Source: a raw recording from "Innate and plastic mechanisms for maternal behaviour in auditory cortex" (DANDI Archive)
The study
Isolated mouse pups emit ultrasonic distress calls, and virgin females can learn to retrieve them while co-housed with a mother and litter. The authors imaged excitatory or inhibitory neurons in auditory cortex of female mice during pure tones, pup calls and tempo-morphed calls, at baseline, first retrieval and 24 h later.

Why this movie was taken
It is one of many, collected to compare responses across calls and stages. It shows mouse NV28 (C57BL/6), a pup-naive virgin at baseline, in vivo. One grey two-photon panel shows a calcium indicator (type not recorded) in inhibitory neurons; a cell brightens as calcium rises with firing. Prototypical calls (the most common interval between syllables) and non-prototypical calls were played; the session name lists j1a and j3a (non-prototypes) and j8a (prototype). Sound times are not stored, so changes cannot be matched to a call. The clip is 58.11 s, 228 frames at about 3.9 per second, from raw frames 121-354 of 1220. Each frame is a 7-frame (1.8 s) running mean, smoothed, so brief events are blurred in time. Contrast is fixed; motion and bleaching are uncorrected; flickering grain is photon noise. Scale not recorded; picture may be rotated or mirrored.

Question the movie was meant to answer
Do inhibitory neurons in a pup-naive female change brightness while pup calls are played, and which ones?

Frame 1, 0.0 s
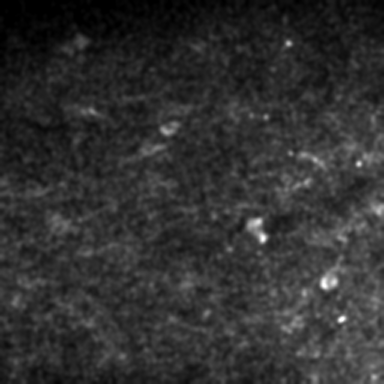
Inhibitory interneurons, a sparse minority of cortical cells, are being filmed in the auditory cortex of a live, pup-naive female. In other work, sound reaches such cells through thalamic and local excitatory inputs; spikes open voltage-gated calcium channels, the indicator brightens within a fraction of a second, and it fades more slowly as calcium is pumped out. The GABA they release sharpens the timing and selectivity of neighbouring excitatory cells, so the recording asks whether calls that do not yet guide this female's behaviour already recruit them.

Few cell bodies stand out. Two are rings with dark centres, one of them with a process leaving its soma, as expected when indicator fills the cytoplasm but is kept out of the nucleus, a sign of healthy expression. A third, two-lobed bright body lacks a clear dark nucleus; it could be a soma with a thick dendrite, two touching cells or an overfilled cell. Thin curved segments are probably dendrites crossing the focal plane, and the dark gap beside the two-lobed body may be a blood vessel.

Resting brightness also depends on indicator level and focus, so this frame gives a starting point and cannot show which cells are firing.

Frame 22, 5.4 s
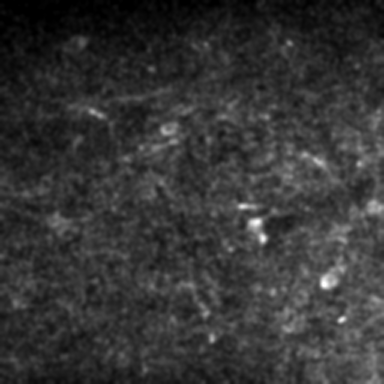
The interneuron cell bodies show no clear calcium rise over these five seconds. The two-lobed body and the upper ring-shaped cell stay near their starting brightness, so neither shows a burst strong enough to stand out after averaging.

The clearest change is in a short process beside the two-lobed body. It begins to brighten at about 3.8 s and roughly triples above its surroundings by 5.4 s, while a dendrite near the upper ring-shaped cell also brightens and the diffuse signal between cells rises slightly. A shared synaptic drive could do this, because dendrites can take up calcium through synaptic receptors and voltage-gated channels without their somata firing. Movement in depth is the main alternative: shifts of a few micrometres can make structures thinner than the focal depth flicker (PMC7318612). The somata and the vessel-like gap keep their places, which argues against a large shift, although the lower ring-shaped cell's partly filled nucleus suggests that the plane may have tilted or drifted a little. Local calcium in fine processes is therefore the better explanation, with small movement still possible.

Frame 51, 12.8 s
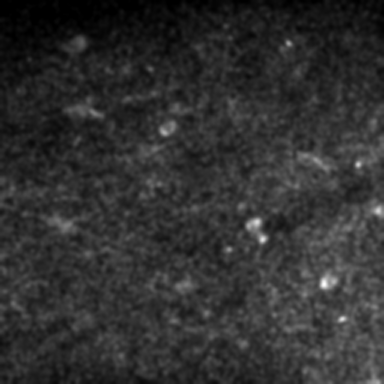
Fine interneuron processes brighten together a second time, while the cell bodies still show no burst. The short process beside the two-lobed body fades by about 7.9 s, peaks again near 10.5 s and is almost gone at 12.8 s. The dendrite near the upper ring-shaped cell peaks at nearly the same moments, around 6.1 and 10.8 s, and the curved dendrite and the diffuse signal from surrounding processes join the second rise. Each pulse lasts about as long as the averaging window, so the underlying events were probably briefer.

Repeated volleys of synaptic input would load dendrites and axons with calcium in this way; in mouse visual cortex, diffuse neuropil signal reflects large aggregates of such processes and is coherent over wide areas (PMC5519560). The two-lobed body and the upper ring-shaped cell stay close to their resting level, and the vessel-like gap and fine tissue pattern keep their places. A depth shift large enough to hide and restore several processes should have disturbed those too. Small movements may still add to the flicker of the thinnest segments.

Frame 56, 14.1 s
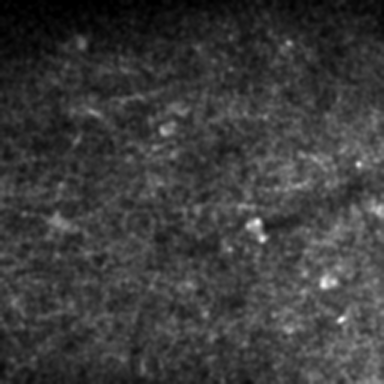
The fine processes between the interneuron cell bodies begin to brighten together, probably because a volley of input has loaded dendrites and axons with calcium across the field. The diffuse signal rises abruptly after about 13.6 s, over nearly the whole tissue, and thin segments above the two-lobed body and around the upper ring-shaped cell come up with it. Averaging spreads a sudden event in time, so the true onset may be almost a second later than it appears.

The bright somata do not share the rise. The two-lobed body, the upper ring-shaped cell and the round, lower ring-shaped soma hold close to their previous level, and the star-shaped soma gains only slightly. In visual cortex, neuropil responses can be stronger and more reliable than those of neighbouring somata (PMC5519560), so input need not make every cell fire. The small bright points and vessel-like gap remain in place, which makes a change of depth a weaker explanation.

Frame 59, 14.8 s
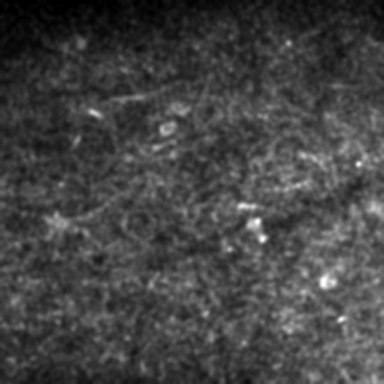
The shared calcium rise in interneuron processes continues, and it now reaches identifiable cells. By 14.8 s the diffuse signal is about one and a half times its level a second and a half earlier. The star-shaped soma brightens along with its long process, as expected if both belong to one cell whose cytoplasm is filling with calcium. The short process beside the two-lobed body about doubles above its surroundings, and the dendrite near the upper ring-shaped cell does the same.

The upper ring-shaped cell's cytoplasm brightens a little, and its dark nucleus stands out more clearly. A modest calcium rise can sharpen such a ring, because the indicator is kept out of the nucleus, so a clearer nuclear outline does not require the tissue to move. The two-lobed body again stays near rest. These cells and processes therefore differ in how strongly they are driven, which a common change of focus explains poorly.

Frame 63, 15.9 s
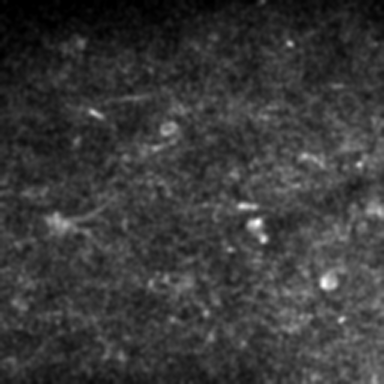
The diffuse calcium signal in interneuron processes falls, mainly after about 15.4 s, while the star-shaped soma keeps brightening. Its rise above its surroundings has about doubled since 12.8 s, and the side-process patch and a compact body near the tissue edge rise more weakly. Soma and neuropil therefore separate in time: a brief volley of input probably arrived first, and the star-shaped interneuron fired during or after it.

The rise and fall of the diffuse signal lie one 1.8 s averaging window apart, so the plateau between them is a single shorter event. The steps are largest in the first frame and then shrink over about a second, which implies a sudden onset followed by a slower decay. Calcium does this, because channels open quickly and pumps clear the ion more slowly; a tissue displacement and return would not favour that shape. The short process beside the two-lobed body still holds its brightness at 15.9 s, and the two-lobed body gains little. Whether a sound triggered the volley cannot be told without sound times.

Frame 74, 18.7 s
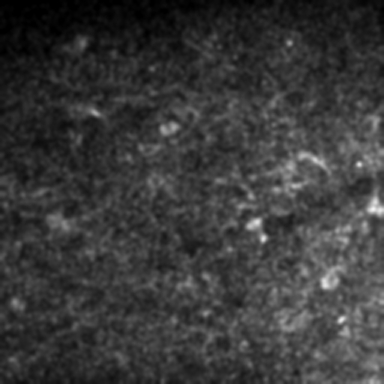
The star-shaped interneuron completes a calcium transient: it peaks near 16.4 s and is back near its earlier level by about 17.7 s, its long process fading with it. That is what clearance after a short burst would produce, and soma and process fading together is expected of one cell. The short process beside the two-lobed body and the diffuse signal have also returned close to rest by about 17.4 s.

A second, weaker rise of the diffuse signal begins near 18 s, strongest around a triangular soma near the tissue edge. This soma and its ascending dendrite brighten from about 17.7 s to 18.7 s, so it is now the best candidate for firing, while the curved dendrite also strengthens. The star-shaped and side-process cells do not join in, which suggests that different inputs reach different parts of the network. The round soma dims somewhat and opens into a ring around its nucleus; a small loss of calcium or slight drift could cause that.

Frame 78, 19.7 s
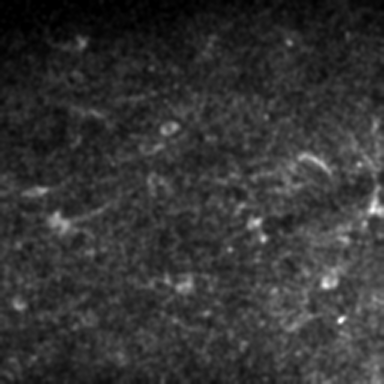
Several interneurons begin to fire together, probably under a shared input. From about 19.2 s the star-shaped soma and its long process brighten, a spindle-shaped soma beside it emerges from near background to almost three times its level above surroundings, and the side-process soma about doubles. The compact body near the edge rises as well. These cells barely show at rest, so calcium entry is enough to make their outlines and processes appear.

Over the same second, much of the diffuse signal and the thin segments above the two-lobed body fade, the two-lobed body dims slightly, and the triangular soma stays bright without a clear further rise. Cell bodies are therefore rising while the general neuropil signal falls, the reverse of what was seen at 14.1 s. Input carried by a few cells rather than by the whole field would fit. GABA released by this group would in turn inhibit its neighbours, but nothing here reports that inhibition.

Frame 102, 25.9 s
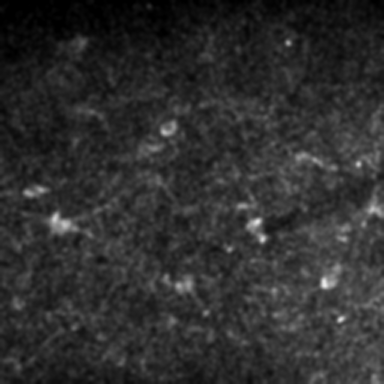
The star-shaped, spindle-shaped and side-process interneurons show a shared calcium transient. They peak within about half a second of each other, at 20.5 to 21.0 s, and fall together by about 22.5 s, as expected if each fired a burst and then cleared its calcium. Their fall is no slower than the averaging window can explain, so the true decay is not resolved.

The cells then part company. The star-shaped soma climbs again from about 24.1 s, and the spindle-shaped soma from about 25.6 s with a darker centre, probably its nucleus. The side-process soma makes only a small second rise. Input therefore overlaps between these cells without being identical. The short process beside the two-lobed body stays moderately bright after 20.7 s while those somata fade and return, so it is not simply driven with them.

The vessel-like gap, the upper ring-shaped cell and the fine tissue pattern hold their places through both rises. Slow drift may alter the thin curved dendrite, but it would not switch these somata on and off selectively.

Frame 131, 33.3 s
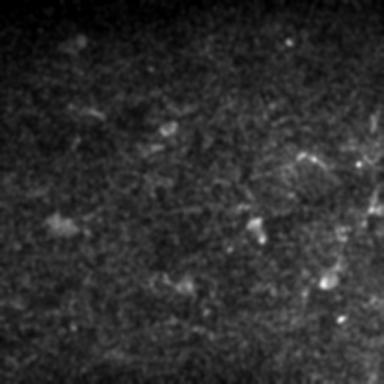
The spindle-shaped interneuron now gives one of the clearest calcium transients so far. It rises within about 1.3 s to a peak at 27.1 s, six times its resting level above surroundings, and is back at rest by about 28.9 s. The star-shaped soma peaks at the same moment with its long process, and then declines more slowly; the side-process soma rises only modestly. Shared input could recruit the first two strongly and the third weakly.

As they fade, another set lights up. The short process beside the two-lobed body and a curved process near the upper ring-shaped cell peak around 28.4 to 28.9 s, and a thin beaded path appears beyond that curved process while the diffuse signal rises slightly. The triangular soma peaks at about 27.6 s. Different interneurons and processes are thus active in turn.

By 33.3 s the star-shaped soma is a dim, smooth profile, as an inactive cell with little calcium would appear. The curved dendrite becomes sharp and beaded, and the round soma is slightly brighter with an ascending process; a small dendritic calcium rise or slight drift could explain these last changes.

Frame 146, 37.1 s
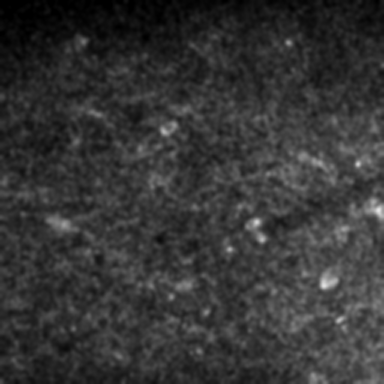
The interneuron cell bodies are mostly quiet, and no soma shows a clear burst. Between 33.8 and about 35.3 s the beaded curved dendrite dims and the round soma falls slightly as its ascending process fades, consistent with calcium leaving after a small rise. The star-shaped and side-process somata stay low, and the short process beside the two-lobed body is near its resting level.

A slower change follows. From about 35.3 s the diffuse signal from fine processes rises steadily, and the triangular soma brightens. Growing input to dendrites and axons could do this before it drives many somata to fire. By 37.1 s the two-lobed body is dim and nearly split into two spots, so its lobes may be two touching cells or a soma joined to a thick dendrite. Slight drift could add to that change in shape, but the other landmarks stay where they were.

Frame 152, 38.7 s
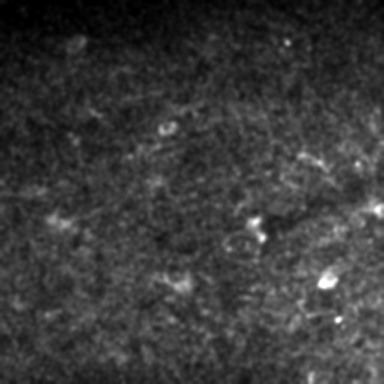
The round interneuron now shows a strong calcium rise. It brightens progressively from about 37.9 s, most clearly at 38.7 s, while keeping its place and much of its outline, as a burst of spikes would do. The triangular soma reaches its brightest level at about 38.4 s, the two-lobed body recovers, and the side-process soma and its process begin to appear. The diffuse neuropil signal stays raised throughout, so activity in fine processes accompanies the start of somatic recruitment. Input spreading through the local network is a likely cause; a shared sound response or a change in arousal could equally provide it.

Beside the two-lobed body, an isolated bright spot becomes part of a thin oval loop, wider than the labelled somata, as the two-lobed body brightens. Rising calcium may be revealing processes too dim to see at rest. They could curve around an unlabelled cell or small vessel; in other work, basket-cell axons surround excitatory somata, but this loop cannot be identified from its shape alone.

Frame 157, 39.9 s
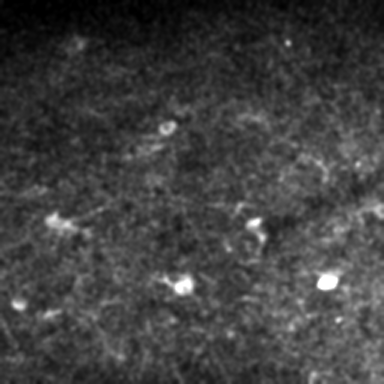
A group of interneurons is now recruited together. The round soma brightens to a full disc and peaks near 39.9 s, while the side-process soma more than doubles above its surroundings around a small darker centre. The star-shaped soma and its long process rise, the compact body near the edge about triples, and the upper ring-shaped cell begins to brighten. Calcium entry during firing explains both the brighter somata and their newly visible processes.

The diffuse signal climbs to its own peak at about 39.9 s, most strongly in the half of the field that holds the round and side-process cells. A broad excitatory volley could fill the fine processes first and then drive more somata. The group is selective, however: the triangular soma falls over the same second and the curved dendrite weakens. Because some cells rise while neighbours fall, all within a stable tissue pattern, a single change of focus is unlikely.

The oval loop stays visible in part as the two-lobed body brightens, with a brighter segment along one side.

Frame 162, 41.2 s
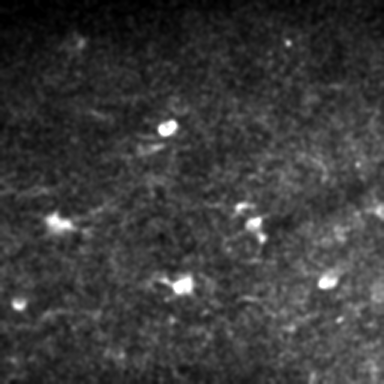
The upper ring-shaped interneuron joins with a strong calcium transient. Its cytoplasm more than doubles above its surroundings between 40.2 and 41.2 s, in place and around a remnant of its dark nucleus, as expected when spikes load calcium into a cell whose nucleus excludes the indicator. The averaging has probably stretched a more abrupt onset.

Other cells are at different stages of the same episode. The star-shaped, side-process and compact edge cells keep brightening, and the two-lobed body, quiet until now, climbs well above its usual level with fine processes attached. The short process beside it more than doubles. The round soma already falls, probably clearing calcium after its earlier peak, and the diffuse signal declines from its maximum near 39.9 s. Interneurons are therefore recruited one after another rather than at one instant. Input arriving in sequence, or different thresholds for firing, could set that order.

The oval loop now appears joined to the two-lobed body by a thin process, so part of it may belong to that cell.

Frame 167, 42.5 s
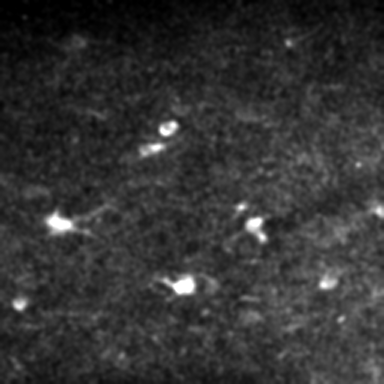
The upper ring-shaped interneuron is probably clearing calcium, since it dims gradually from about 41.5 s in place and its dark nucleus reopens as the cytoplasm fades. An elongated soma-like profile beside it does the opposite: it brightens strongly from about 41.7 s, more than doubling by 42.5 s. Two neighbours changing in opposite directions point to separate bursts of firing rather than a shared shift of focus.

The star-shaped soma is still rising, and its processes become clearer with it, including a second one, as calcium fills the cell. The two-lobed body also keeps brightening, while the short process beside it has begun to fall and shrinks to a spot. Soma and process peak at different times, so that process may belong to another cell. The side-process soma remains very bright, with a curved process emerging beside it; it reaches the top of the display scale, so its true peak is hidden. The round soma has nearly returned to its resting level.

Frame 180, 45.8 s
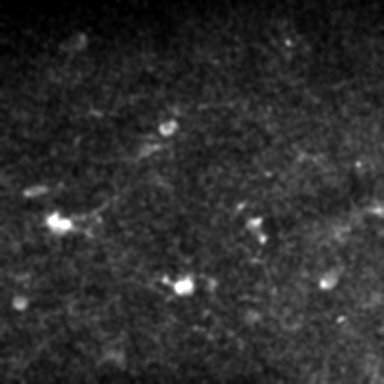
The elongated cell beside the upper ring-shaped interneuron completes a calcium transient. It peaks near 43.3 s, about five times its resting level above surroundings, then fades over roughly three seconds. A rise faster than the decay is what spikes followed by calcium clearance produce. The upper ring-shaped cell continues to dim until about 44.0 s and then makes a smaller second rise to 45.6 s, probably another short burst.

The two-lobed body reaches its strongest level at about 43.0 s and drops by 44.8 s, its lobes separating again as it dims. It too was therefore active, but later than the round cell. The spindle-shaped soma re-emerges from about 44.0 s and peaks near 45.3 s. The star-shaped and side-process somata stay very bright throughout, and the compact edge body declines gradually. Sustained or repeated firing could keep them loaded with calcium, although both brightest somata are clipped at the top of the display scale, which flattens their course.

The diffuse signal has meanwhile fallen below its level of a few seconds earlier, so activity in these cells outlasts the broad signal in fine processes.

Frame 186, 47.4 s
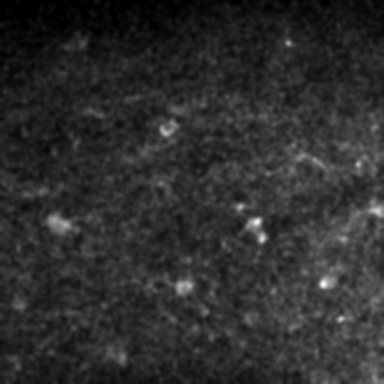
The long shared episode ends as several interneurons lose calcium together. The star-shaped, side-process and spindle-shaped somata and the compact edge body begin to fall at about 46.1 s, and most of the drop is complete by 47.4 s. The star-shaped cell's processes fade with its soma, leaving a smooth, dim profile like the one at 33.3 s, as expected of a cell returning to its resting signal. The side-process soma keeps its outline while its darker nucleus becomes visible again.

Cells some distance apart stopping within the same second suggests that they lost a common drive, or were inhibited together. The movie cannot tell these apart. The averaging window limits how precisely their stopping times can be compared, so the end of firing may have been more abrupt than it looks. The upper ring-shaped cell falls less, and the two-lobed body and round soma change little because they had already returned near rest. The curved dendrite brightens slightly, a small local change within otherwise steady tissue.

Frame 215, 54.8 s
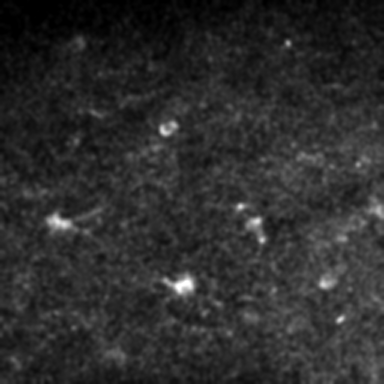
The side-process interneuron fires again by the end of this interval, most probably in a second burst. Its soma rises modestly around 50.7 s as its process becomes clear, dips near 52.2 s, and then brightens from about 53.0 s to a level at 54.8 s that is more than twice its level at 52.2 s above surroundings. The star-shaped soma brightens to a peak at nearly the same time, with its long process and a second branch, and the upper ring-shaped cell makes a weaker rise. The compact edge body, the elongated cell and the spindle-shaped soma stay near rest, so only part of the earlier group is recruited.

The short process beside the two-lobed body peaks alone with a faint thin process at about 48.6 s, when no soma bursts, and again with these cells at about 54.5 s. Local input could drive it in the first case and shared input in the second. The round soma dims slightly. Its slow fall could include bleaching or slight drift, but the rises themselves occur in place and only in particular cells.

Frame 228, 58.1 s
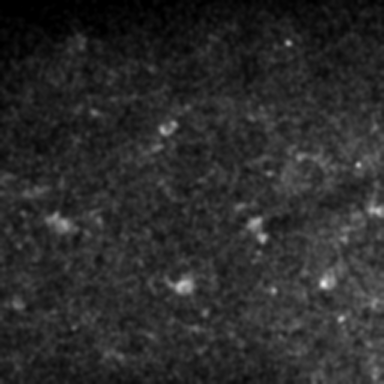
The side-process interneuron is probably clearing calcium after its burst. Its soma falls from 54.8 s to about 56.1 s and then levels off above its earlier resting signal, while its process remains visible. The star-shaped soma and its long process dim over the same period, and the upper ring-shaped cell returns to rest by about 57.3 s. Pumps lowering calcium after shared firing would produce this, but the fall is no longer than the averaging window, so the rate of clearance is not resolved.

The side-process and star-shaped cells also peaked and fell together near 20.7 s and in the long episode that began near 39 s. Repeated pairing suggests shared synaptic input, or a common change in arousal. Other changes are small: the round soma brightens slightly around 55.8 s and gains an upward extension, and the two-lobed body dims after about 56.3 s. Slight drift could account for these. No further burst appears before the end, and with no sound times none of the activity can be tied to a call.

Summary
In other work, calcium in the cell bodies of cortical GABAergic neurons tracks firing rate, with a smaller signal per spike than in excitatory cells (PMC6664352). Here, in a pup-naive female, the tissue held nearly still and interneurons brightened in place, so calcium is the best explanation for the large changes. At first, near 6 and 10.5 s, mainly thin processes brightened. Around 15 s a brief pulse of signal swept the fine processes across the field, with a sudden onset and slower fall, and the star-shaped cell rose after it. The star-shaped, spindle-shaped and side-process somata brightened together near 20.7 s, and the first two strongly again at 27.1 s. The strongest episode ran from about 38 to 47 s. Diffuse process signal and the round soma peaked near 39.9 s, then the upper ring-shaped cell at 41.5 s, and the two-lobed body and elongated cell near 43 s. The star-shaped and side-process somata stayed very bright until about 46 s and fell together. They rose again, more weakly, at 54.8 s. Outside these events most somata were dim.

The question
The movie answers this partly. Inhibitory neurons clearly change brightness in this naive female, and activity is the likely cause for the star-shaped, side-process, spindle-shaped, upper ring-shaped, elongated, round and two-lobed cells and a compact body near the edge. The tissue's fine pattern, vessel-like gap and small bright points stay in place, with sideways drift under about a tenth of a soma's width. Small depth shifts remain uncorrected and could matter for the thinnest processes, but they would not make one soma rise as its neighbour falls. Comparing 37.1, 41.2, 43.0 and 47.4 s shows this best. A response to calls is not shown, because sound times are missing; the frames cannot separate prototypical from non-prototypical calls, or sound-driven from spontaneous activity.

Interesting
1. The star-shaped and side-process interneurons repeatedly brighten together, and the spindle-shaped cell joins the star-shaped one only at some times. In a second recording of this field, with prototypical calls, several of the same cells again rose together. They could share synaptic input, be electrically coupled, as layer 1 interneurons can be (PMC4987578), or follow arousal, whose effects in auditory cortex are subtle and differ between cells (PMC10216262). Confidence in the shared activity is fairly high, in its cause low. Sound times, pupil and running records, and paired recordings would separate these.

2. During the strongest episode cells peaked in sequence over about three seconds, after the diffuse process signal peaked. Input could reach cells in turn, or inhibition between interneurons could delay some. Confidence in the order is moderate, since averaging blurs times by up to about a second and the brightest cells are clipped. Unaveraged traces over many trials would test whether the order repeats.

3. The short process beside the two-lobed body often brightens while that soma hardly changes, as at 10.5 and 48.6 s. It could be a dendrite taking up calcium locally, or belong to another cell. At 38.7 s a thin oval loop also appears beside this body and later seems joined to it, perhaps its own processes around an unlabelled cell or small vessel. Confidence is low. A depth stack with a calcium-independent label would trace both and test for depth movement.

